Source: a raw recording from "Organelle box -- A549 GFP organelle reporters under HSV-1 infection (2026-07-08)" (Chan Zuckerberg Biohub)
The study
Live A549 human lung adenocarcinoma cells, each well carrying one GFP-tagged organelle marker, are left uninfected or given mCherry-tagged herpes simplex virus 1 (HSV-1) at MOI 3 and imaged by spinning-disk confocal.

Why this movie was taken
It is one of 18 uninfected control fields for this marker (wells A2, D2), to compare with 32 infected fields (wells B2, C2). The collection follows organelles with and without infection; this field was not chosen for any event. Top left: GFP-TOMM20, mitochondrial outer membrane, a maximum projection that may not span the cells' whole depth. Top right: label-free phase reconstructed from brightfield, one plane. Bottom left: viral mCherry channel, one plane; no virus was added here. Bottom right: Hoechst (DNA), one plane. Seven frames, at 0, 3, 6, 9, 12, 15 and 18 h after virus was added to the infected wells; 0.351 µm per pixel. Cells can move, divide or detach unseen between frames. Fluorescence has gamma 0.7 and fixed contrast; the brightest parts can saturate. Bleaching, drift and focus are uncorrected. Fields of one well may overlap and are not independent replicates.

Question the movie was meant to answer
Without virus, do the mitochondrial marker, nuclei and cell layer change over 18 h, and if so how?

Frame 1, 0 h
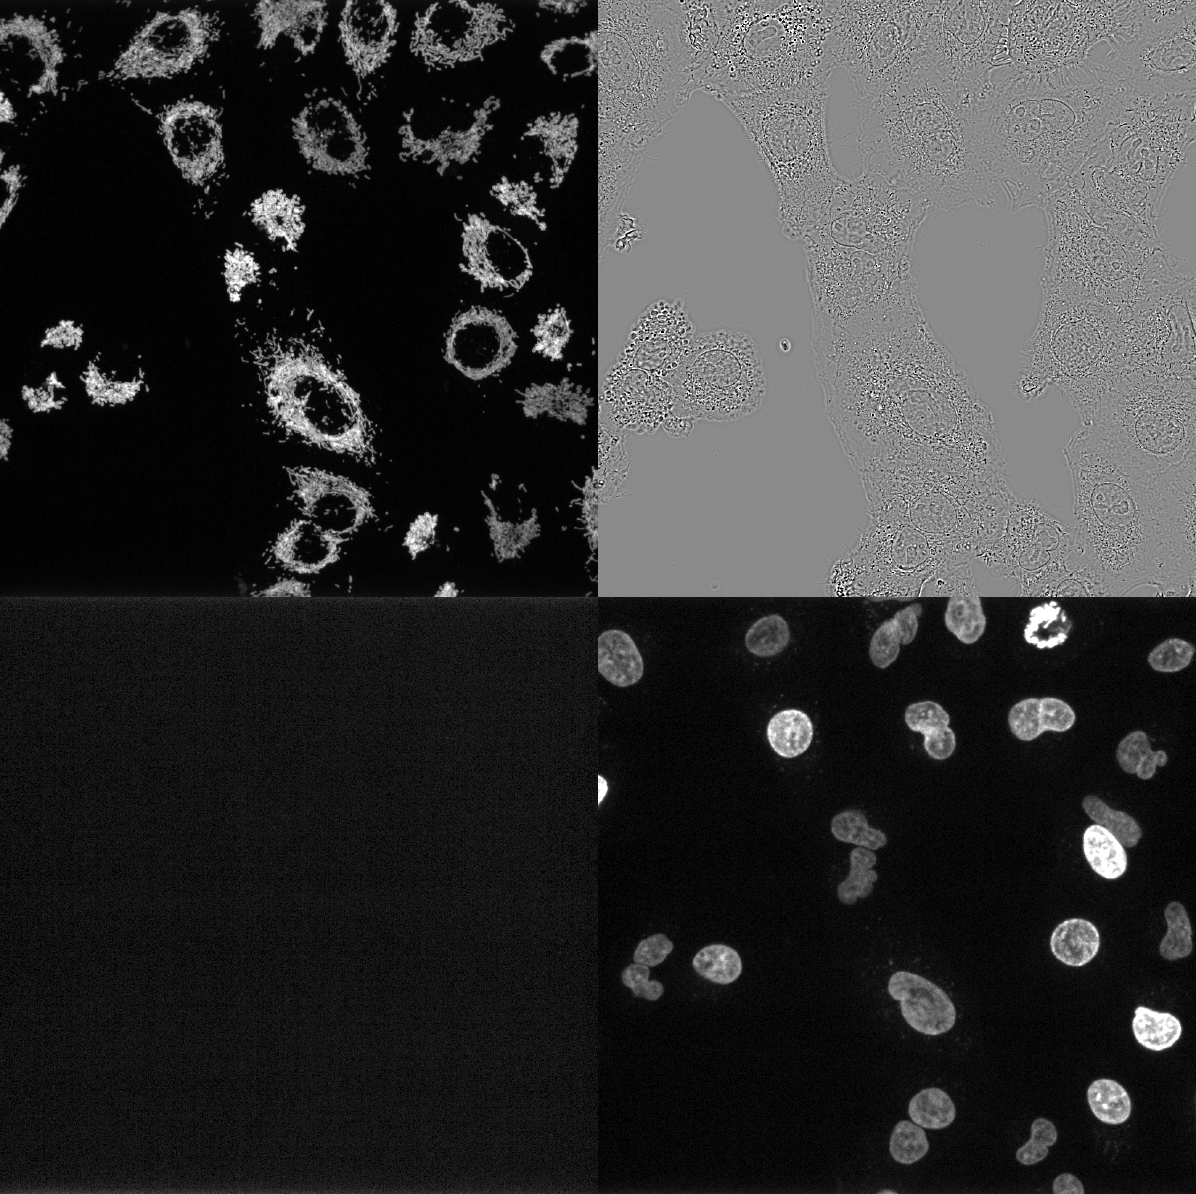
These A549 lung adenocarcinoma cells carry GFP on TOMM20, a receptor of the TOM complex that imports nuclear-encoded proteins through the mitochondrial outer membrane. The marker therefore maps mitochondrial shape and position, not respiration or membrane potential. Mitochondria normally fuse, divide and travel along microtubules, and cells redistribute them as they spread, migrate and divide. This uninfected field tests how far such ordinary behaviour, plus growth and 18 h of imaging, alters the cells without HSV-1.

At the start the cells form an incomplete layer: well-spread, contacting cells border large open spaces, and a small, granular cluster sits apart. Many spread cells hold dense perinuclear networks of short tubules that thin toward the periphery. Others pack mitochondria into a compact mass on one side of the nucleus, often beside an indented nucleus, probably near the centrosome. The two such neighbours near the centre may be recent sisters, but no division was seen.

Nuclei range from oval to bent or lobed, and Hoechst intensity varies, perhaps with DNA content, compaction or dye uptake. One cell near the upper edge has an intensely stained, irregular chromatin ring, most like a prometaphase rosette, with tubular mitochondria around it, so the population is probably cycling. The viral mCherry channel shows only background, as expected.

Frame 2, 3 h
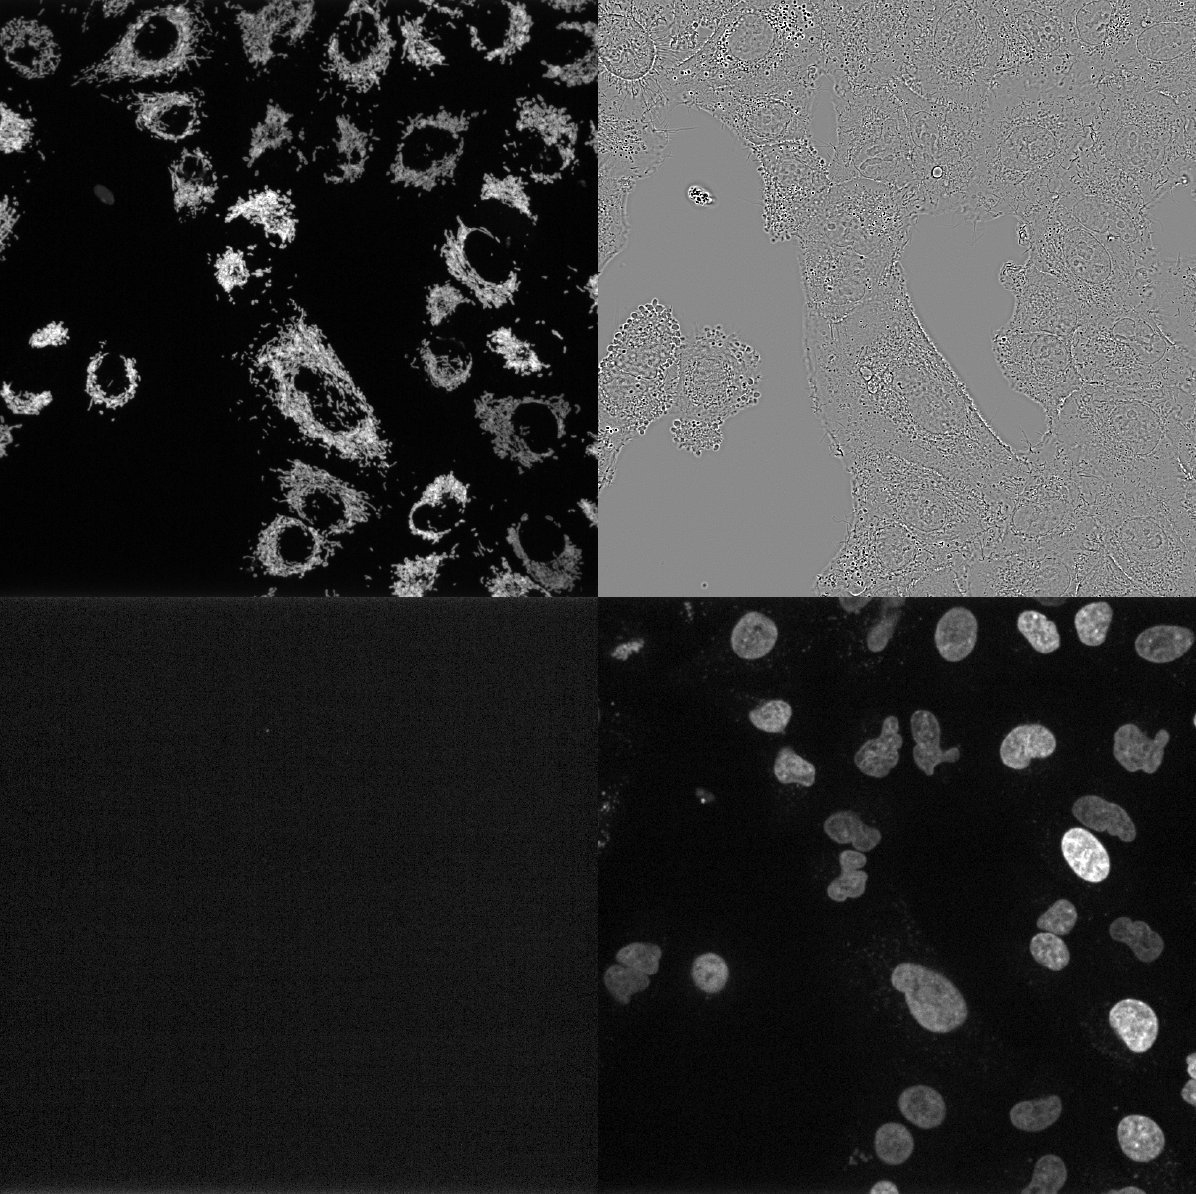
At least one cell has completed mitosis, and the layer is closing its gaps through division and spreading. The prometaphase cell near the upper edge is replaced by two smaller nuclei, each with its own tubular mitochondria. Two other single round nuclei, in the upper left of the layer and along the right side of the central gap, have also given way to close pairs of smaller nuclei. Their mitochondrial rings are now two separate networks, so these cells probably divided and partitioned their mitochondria.

A cell at the upper left has rounded up, with compact, irregular chromatin and short mitochondria dispersed around it, suggesting mitosis. In dividing cells generally, CDK1-driven DRP1 activity fragments mitochondria and helps distribute them.

The central gap has narrowed and its lower end has sealed as cells meet. In the isolated cluster, one cell's mitochondria have shifted from a crescent to a perinuclear ring, showing such polarity is reversible. The central pair keeps lobed nuclei and compact mitochondria, which weakens the recent-sister idea. Viral mCherry remains at background.

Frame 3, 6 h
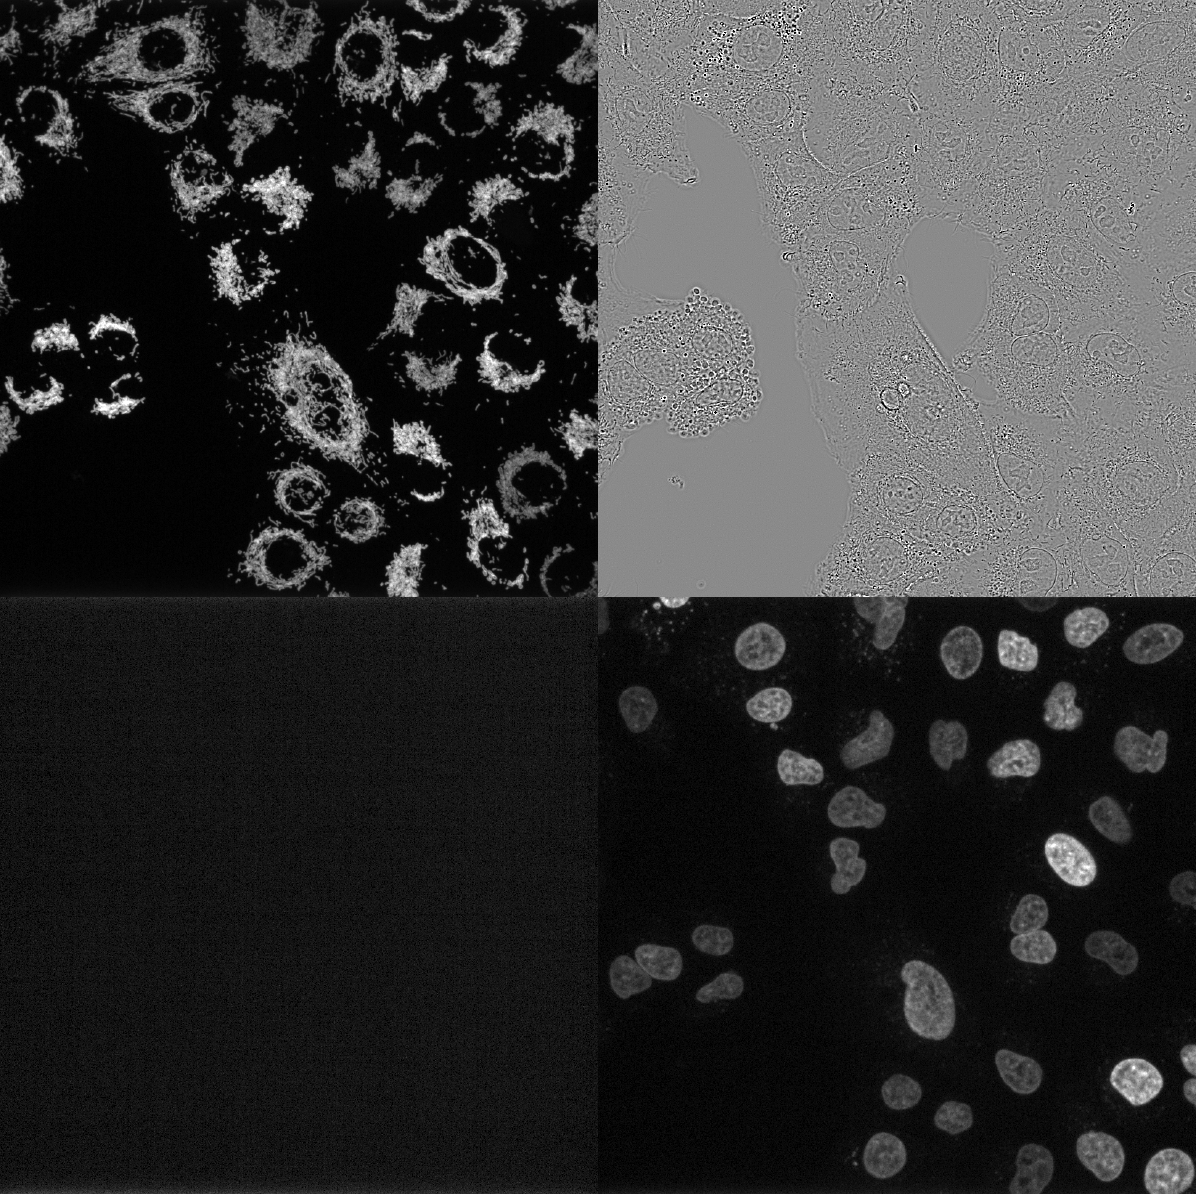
Division continues, and the daughters rebuild interphase mitochondrial networks within the interval. In the isolated cluster, the round nucleus that had a mitochondrial ring is replaced by two smaller nuclei. Their dense crescents lie on opposite outer sides, probably reflecting centrosome positions after division. A cell at the lower margin has also become two small round nuclei, each ringed by tubules, and the kidney-shaped nucleus in the upper right probably divided too. The rounded mitotic cell at the upper left is gone; a nucleus below its former site could be a daughter or a neighbour that moved in.

Cells keep spreading, shrinking the central gap to a small oval and closing the slit above it. Non-dividing cells rearrange as well: the cell with the brightest Hoechst signal turns its crescent into a complete ring. In the giant cell, phase-visible vesicles beside the nucleus have grown: several of about 4 µm were already there at 3 h, and the largest is now about 7 µm, filling a hole in the mitochondrial network. Gradual swelling or fusion of vacuoles or macropinosomes would fit. Viral mCherry remains at background.

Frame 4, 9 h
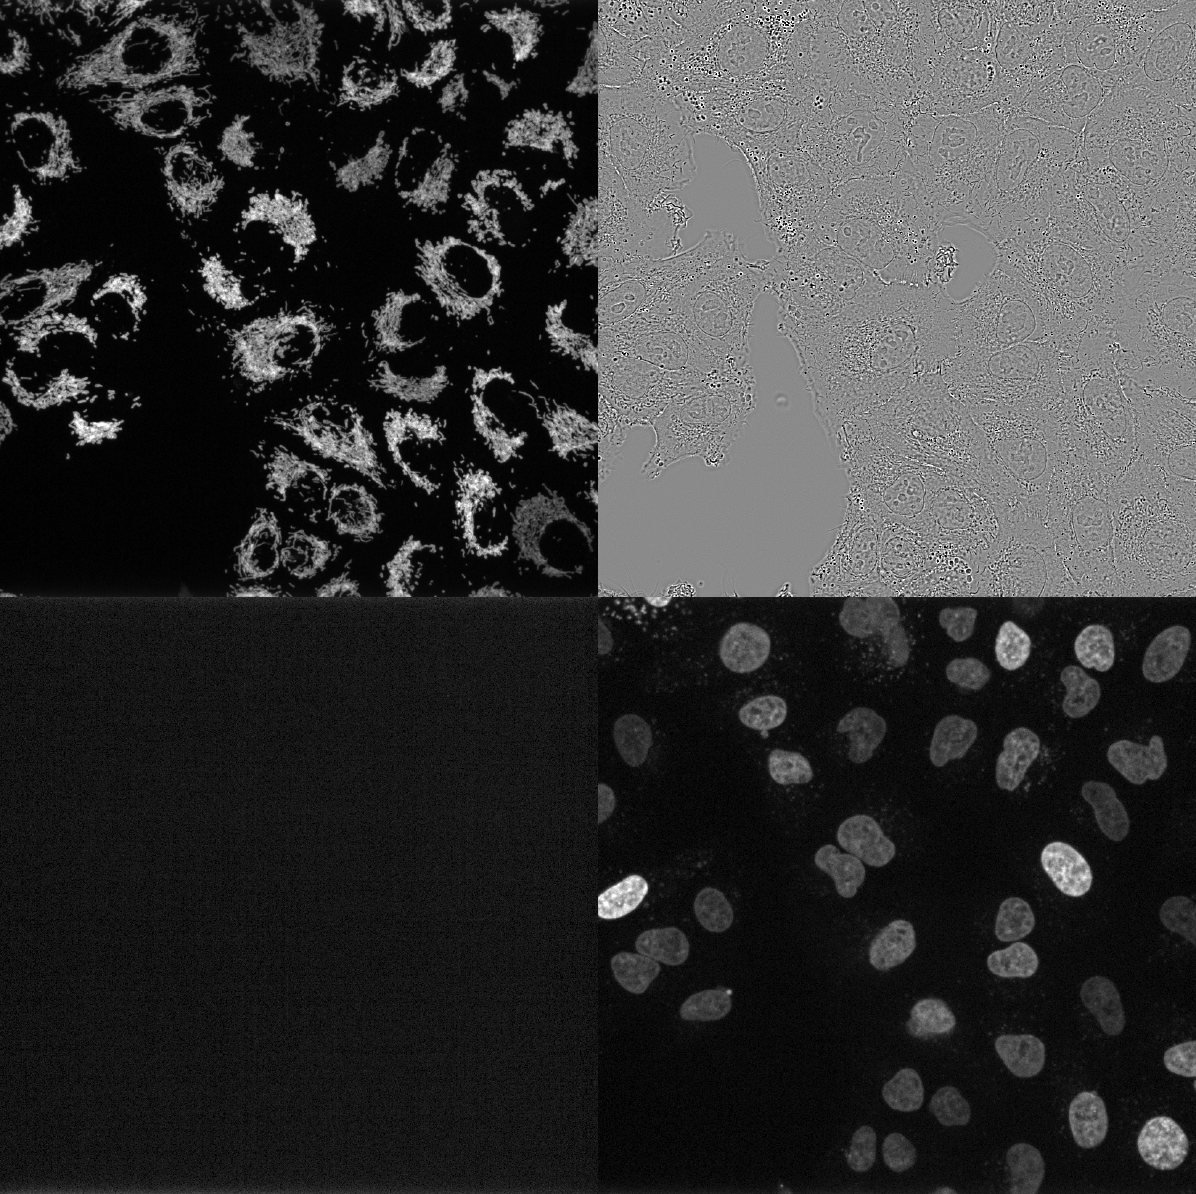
Division has reached even the giant cell, so its great size and vesicles at 6 h did not mark a cell about to die. Its single large nucleus is replaced by two smaller ones of similar Hoechst content, each with its own tubular mitochondrial network, and the large vesicles are no longer evident. Mitosis itself fell between frames. The round nucleus at the lower margin and an oval one near the upper edge have likewise given way to close pairs, probably daughters.

The isolated cluster has flattened and spread until it touches the main layer, dividing the large open space. Its cells probably gained adhesion and extended actin-driven lamellipodia; their mitochondria have opened from compact crescents into broader arcs. A brightly stained nucleus with long tubular mitochondria now sits beside the cluster at the field's edge, probably a cell that migrated in.

The central gap keeps shrinking. A granular body without nuclear or mitochondrial signal bulges into it from the advancing cell margin, and a similar one lies on the edge of the upper-left opening. Their attachment to free edges suggests membrane ruffles or blebs, though stuck debris is possible. The lobed central pair persists undivided, and viral mCherry stays at background.

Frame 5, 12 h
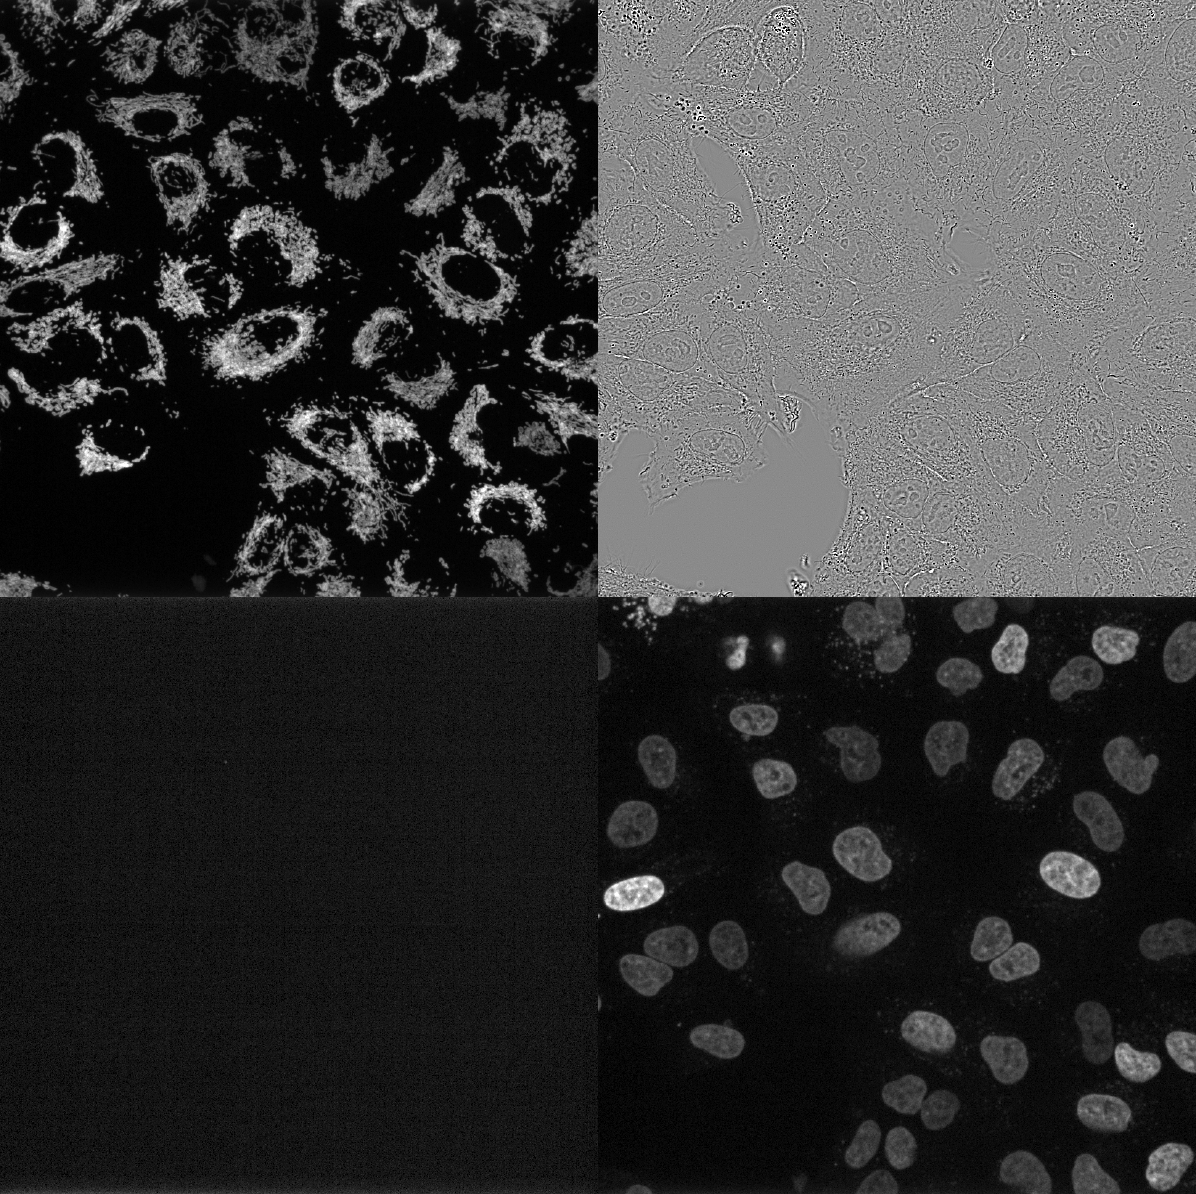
The layer is still proliferating, and this frame catches one cell close to finishing division. At the upper left, a large round nucleus whose cell had long radiating tubules is replaced by two small, compact chromatin masses in adjacent rounded cell bodies, each with its own mitochondria. This fits telophase or cytokinesis better than apoptosis, which would not be expected to give two paired, intact cells. The bright round nucleus at the lower right has probably divided too: weakly GFP-positive cells lie near its former site, as expected if daughters inherit a low-expressing parent's marker level, though the pairing is uncertain.

Cells of the former cluster and main layer have now joined, closing the channel between them and shrinking the remaining spaces. The central lobed pair has separated: the cell nearer the closing channel moved toward it, and its compact mitochondria now flank the nucleus. Its earlier compact polarity was therefore reversible, probably relaxing as it spread. Networks elsewhere remain tubular, and mCherry stays at background.

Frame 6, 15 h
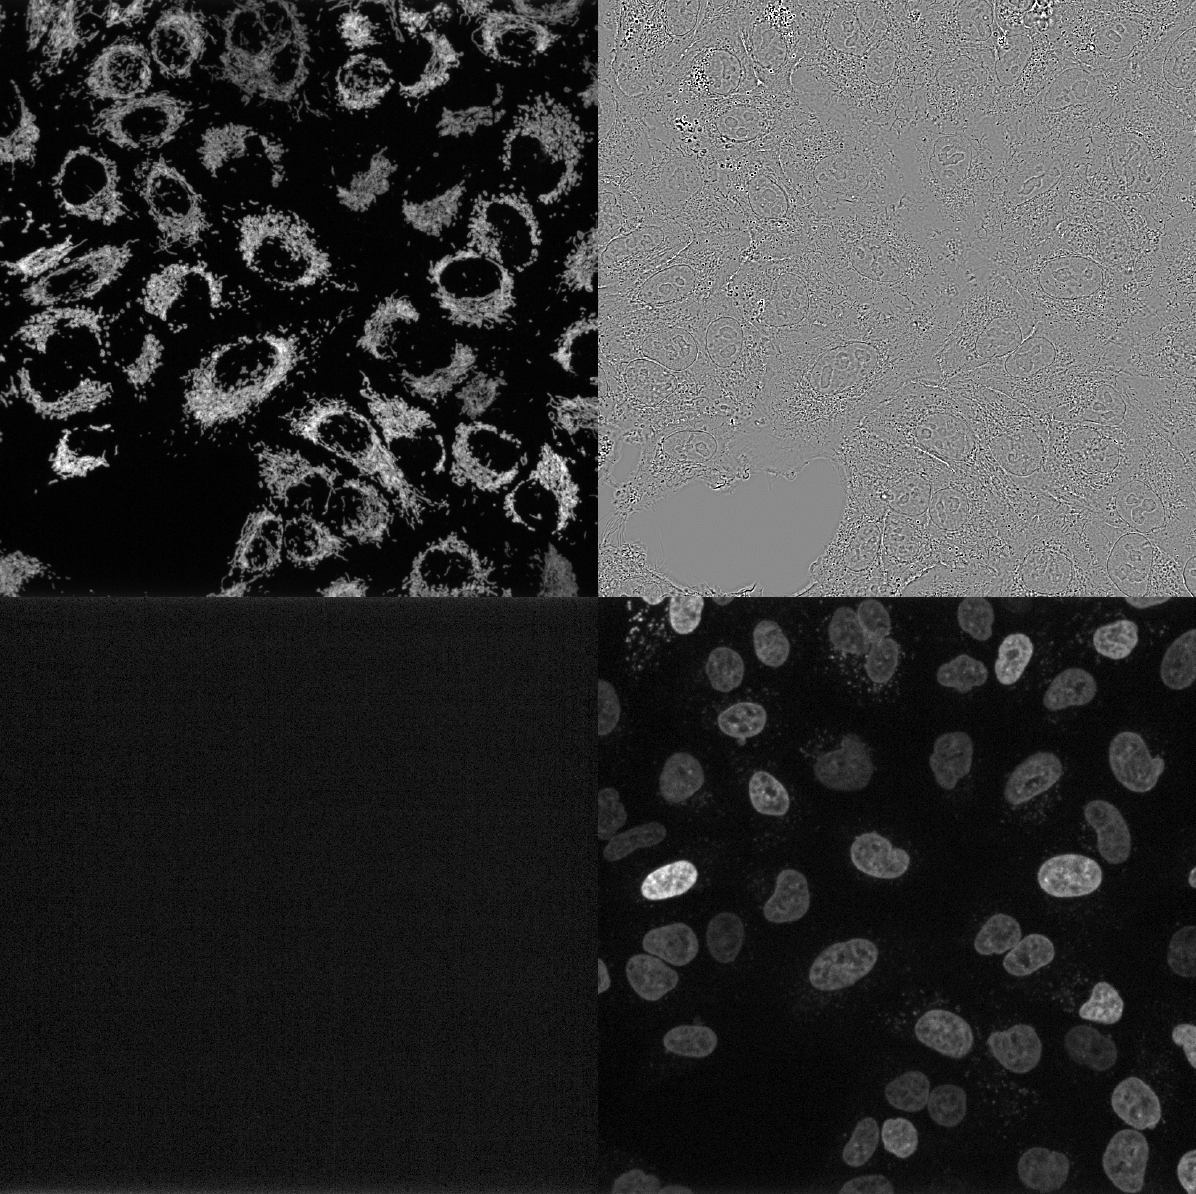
The layer is close to confluence, with about 5% of the field still open, and the late-dividing cell has finished dividing. The two compact chromatin masses at the upper left have become flattened interphase nuclei, each with its own ring of mitochondria, which confirms telophase rather than apoptosis. Near the left edge, a round nucleus with a full mitochondrial ring is replaced by two nuclei, one elongated; this could be another division or cells moving in from outside. No mitotic figure is visible now.

Cells have sealed the long upper-left slit and the last remnant of the central gap, and the upper margin of the remaining space is advancing, probably by lamellipodial spreading. Contact does not stop movement: a weakly GFP-positive cell at the lower right has slipped between its neighbours, away from its possible sister.

Mitochondrial crescents have closed toward rings in the formerly paired central cell and in a lower-right cell. Some cells, such as a large one at the upper right, hold granular networks while others stay tubular. The share of mitochondrial area in short pieces has not risen since 12 h (about 4%), so there is no sign of fission across the layer. mCherry remains at background.

